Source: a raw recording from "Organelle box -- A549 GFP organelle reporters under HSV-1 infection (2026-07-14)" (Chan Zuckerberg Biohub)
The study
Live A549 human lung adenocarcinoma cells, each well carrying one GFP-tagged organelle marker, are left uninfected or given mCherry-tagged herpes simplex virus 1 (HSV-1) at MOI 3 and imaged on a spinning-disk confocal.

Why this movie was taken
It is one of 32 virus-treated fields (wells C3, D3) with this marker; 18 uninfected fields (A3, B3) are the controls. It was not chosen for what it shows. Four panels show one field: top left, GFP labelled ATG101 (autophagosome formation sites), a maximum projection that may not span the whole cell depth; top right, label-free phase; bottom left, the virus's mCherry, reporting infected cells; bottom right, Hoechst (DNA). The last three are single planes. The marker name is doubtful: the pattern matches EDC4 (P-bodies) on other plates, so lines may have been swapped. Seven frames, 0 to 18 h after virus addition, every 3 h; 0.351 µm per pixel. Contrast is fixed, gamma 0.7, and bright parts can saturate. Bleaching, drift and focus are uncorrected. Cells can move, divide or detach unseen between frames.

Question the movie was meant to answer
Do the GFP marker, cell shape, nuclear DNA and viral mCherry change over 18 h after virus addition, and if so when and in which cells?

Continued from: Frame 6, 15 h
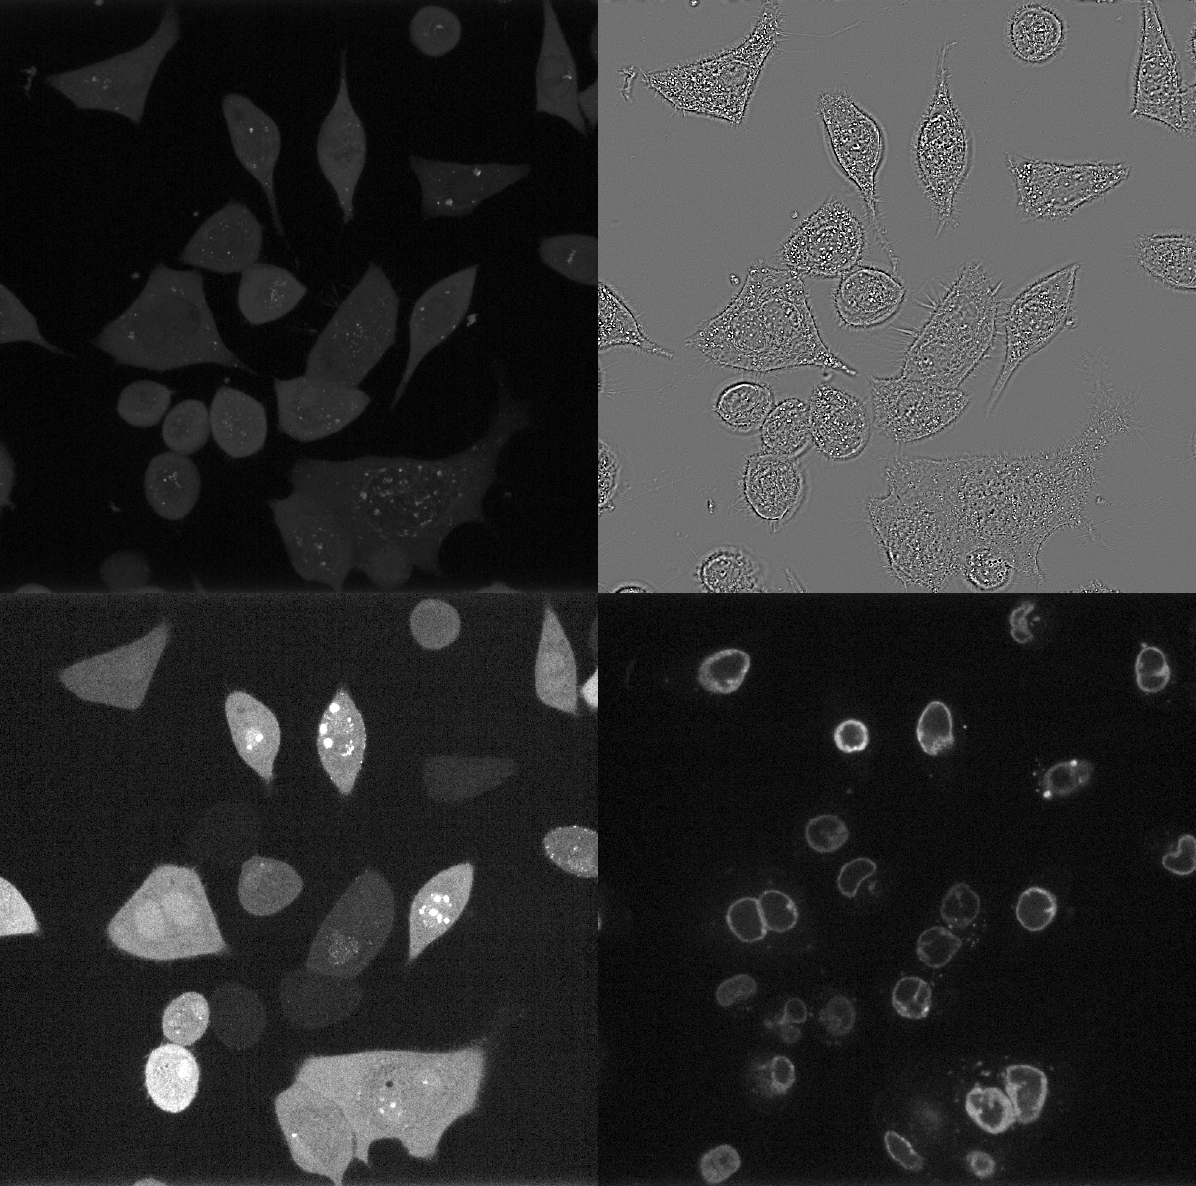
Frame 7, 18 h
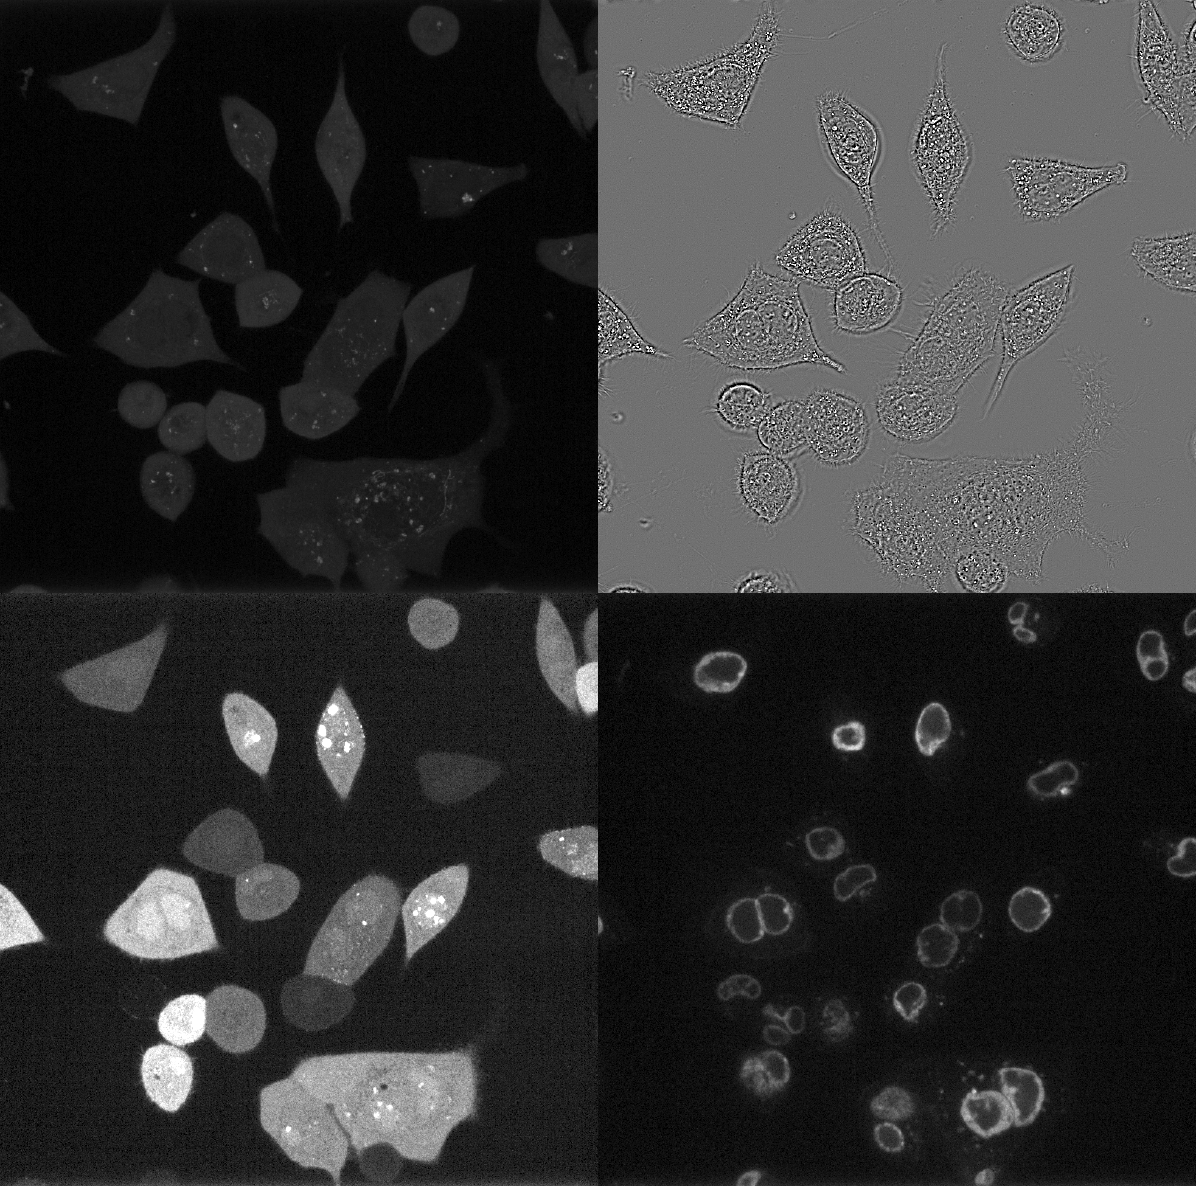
HSV-1 expression is still climbing in late-infected cells while the first-lit ones, such as the spindle and compact cells, approach a plateau, up only about a tenth since 15 h. In the lower cluster, the small cell that carried specks at 15 h has nearly doubled and partly saturates, its neighbour has brightened about sixfold, and the rounded cell beneath the giant one has become clearly positive.

In the elongated, probably fused right-hand cluster body, diffuse mCherry has more than tripled, now fills both nuclear areas, and specks are spread through the cytoplasm. This would fit assembled particles leaving the nucleus, although a single plane cannot trace them.

The last dark cluster cell has only a trace of internal mCherry, but its nucleus has hollowed into several pockets, and faint specks outline its edge and a thread reaching its saturated neighbour. They may be virus from neighbours stuck to its surface, which makes local spread more plausible without proving it.

Most cells remain attached, with no obvious lysis. The giant cell's GFP puncta remain coarse and as numerous as at 15 h, but are now grouped mainly around one nucleus, with a long curved row beside the other, so they persist through advanced infection, whichever marker this is.

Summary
HSV-1 delivers its genome to the nucleus, replicates there, and makes tagged protein that accumulates in nucleus and cytoplasm. All cells lack detectable mCherry at 0 and 3 h. By 6 h a minority express it, and nuclei in the brightest cells and the giant cell have DNA pushed to the rim, as expected if replication compartments fill the interior. At 9 h the spindle and right-hand compact cells have bright foci, possibly capsid assembly sites or aggregates of tagged protein, whose identity is unstated. Edge specks in the compact cell suggest outward transport. New cells light up through 18 h, while the earliest level off only between 15 and 18 h, partly hidden by saturation. Late primary infection and spread between cells both remain possible.

Host cells vary: some round by 3 to 6 h and re-extend, others retract with knobbly edges and become smooth and round. Most stay attached without obvious lysis. GFP puncta fade, return and regroup, persisting in strongly infected cells.

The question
This field answers much of it. Viral mCherry rises from background at 0 and 3 h to five cells at 6 h, more at 9 h and nearly all by 18 h. Nuclear DNA changes from textured chromatin to thin rims, first in early-infected cells (6 h) and later in the cluster (9 to 18 h); three uninfected fields examined show no comparable rims. Cell cover falls from about 45% to 27% of the field, and falls in two other infected fields, while it rises in the three uninfected fields, where cells multiply. Net shrinkage is therefore associated with virus, although single-cell rounding does not track mCherry. Diffuse GFP falls by about a third here and by some 40% in the other infected fields, but ends no lower than it began in the uninfected ones, which argues against bleaching; cells still without mCherry dim too. Lost host protein synthesis could explain this but is not measured. The fall in puncta over 0 to 6 h occurs without virus. The giant cell's streaks at 9 h and coarse puncta from 15 h are single-cell observations. Marker identity stays unresolved.

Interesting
1. Two cluster cells may have fused. Outlines separate at 9 h are joined by 12 h and form one elongated body with two nuclei at 15 h; cytoplasmic mCherry is even along it and sharply different from the touching neighbour, yet specks lie over only one nucleus until 18 h. Fusion could let one infected nucleus supply the other. It is rare in ordinary HSV-1 infection (PMC5962101), and overlap is possible. Confidence is moderate. Membrane labelling, z-stacks and mixing differently labelled cells would test it.

2. Nuclear hollowing can precede strong mCherry. The rounded cell at the upper margin has a crescent-shaped DNA rim at 9 h with barely any mCherry, which is about tenfold higher by 15 h. DNA shape could mark infection earlier. Confidence is moderate, since one cell carries it and focus varies. Tracking rims with ICP4 or ICP8 staining, with and without a polymerase inhibitor, would test it.

3. Infected cells distribute mCherry differently: the spindle cell has large nuclear foci, whereas the binucleate cluster cell has diffuse nuclear enrichment despite strong signal at 15 to 18 h. This may reflect assembly stage or aggregation, which in tagged capsid-protein viruses depends on infection progress (PMC3432071). Confidence is high for the difference, low for the cause. Capsid staining and electron microscopy of the same cells would test it.

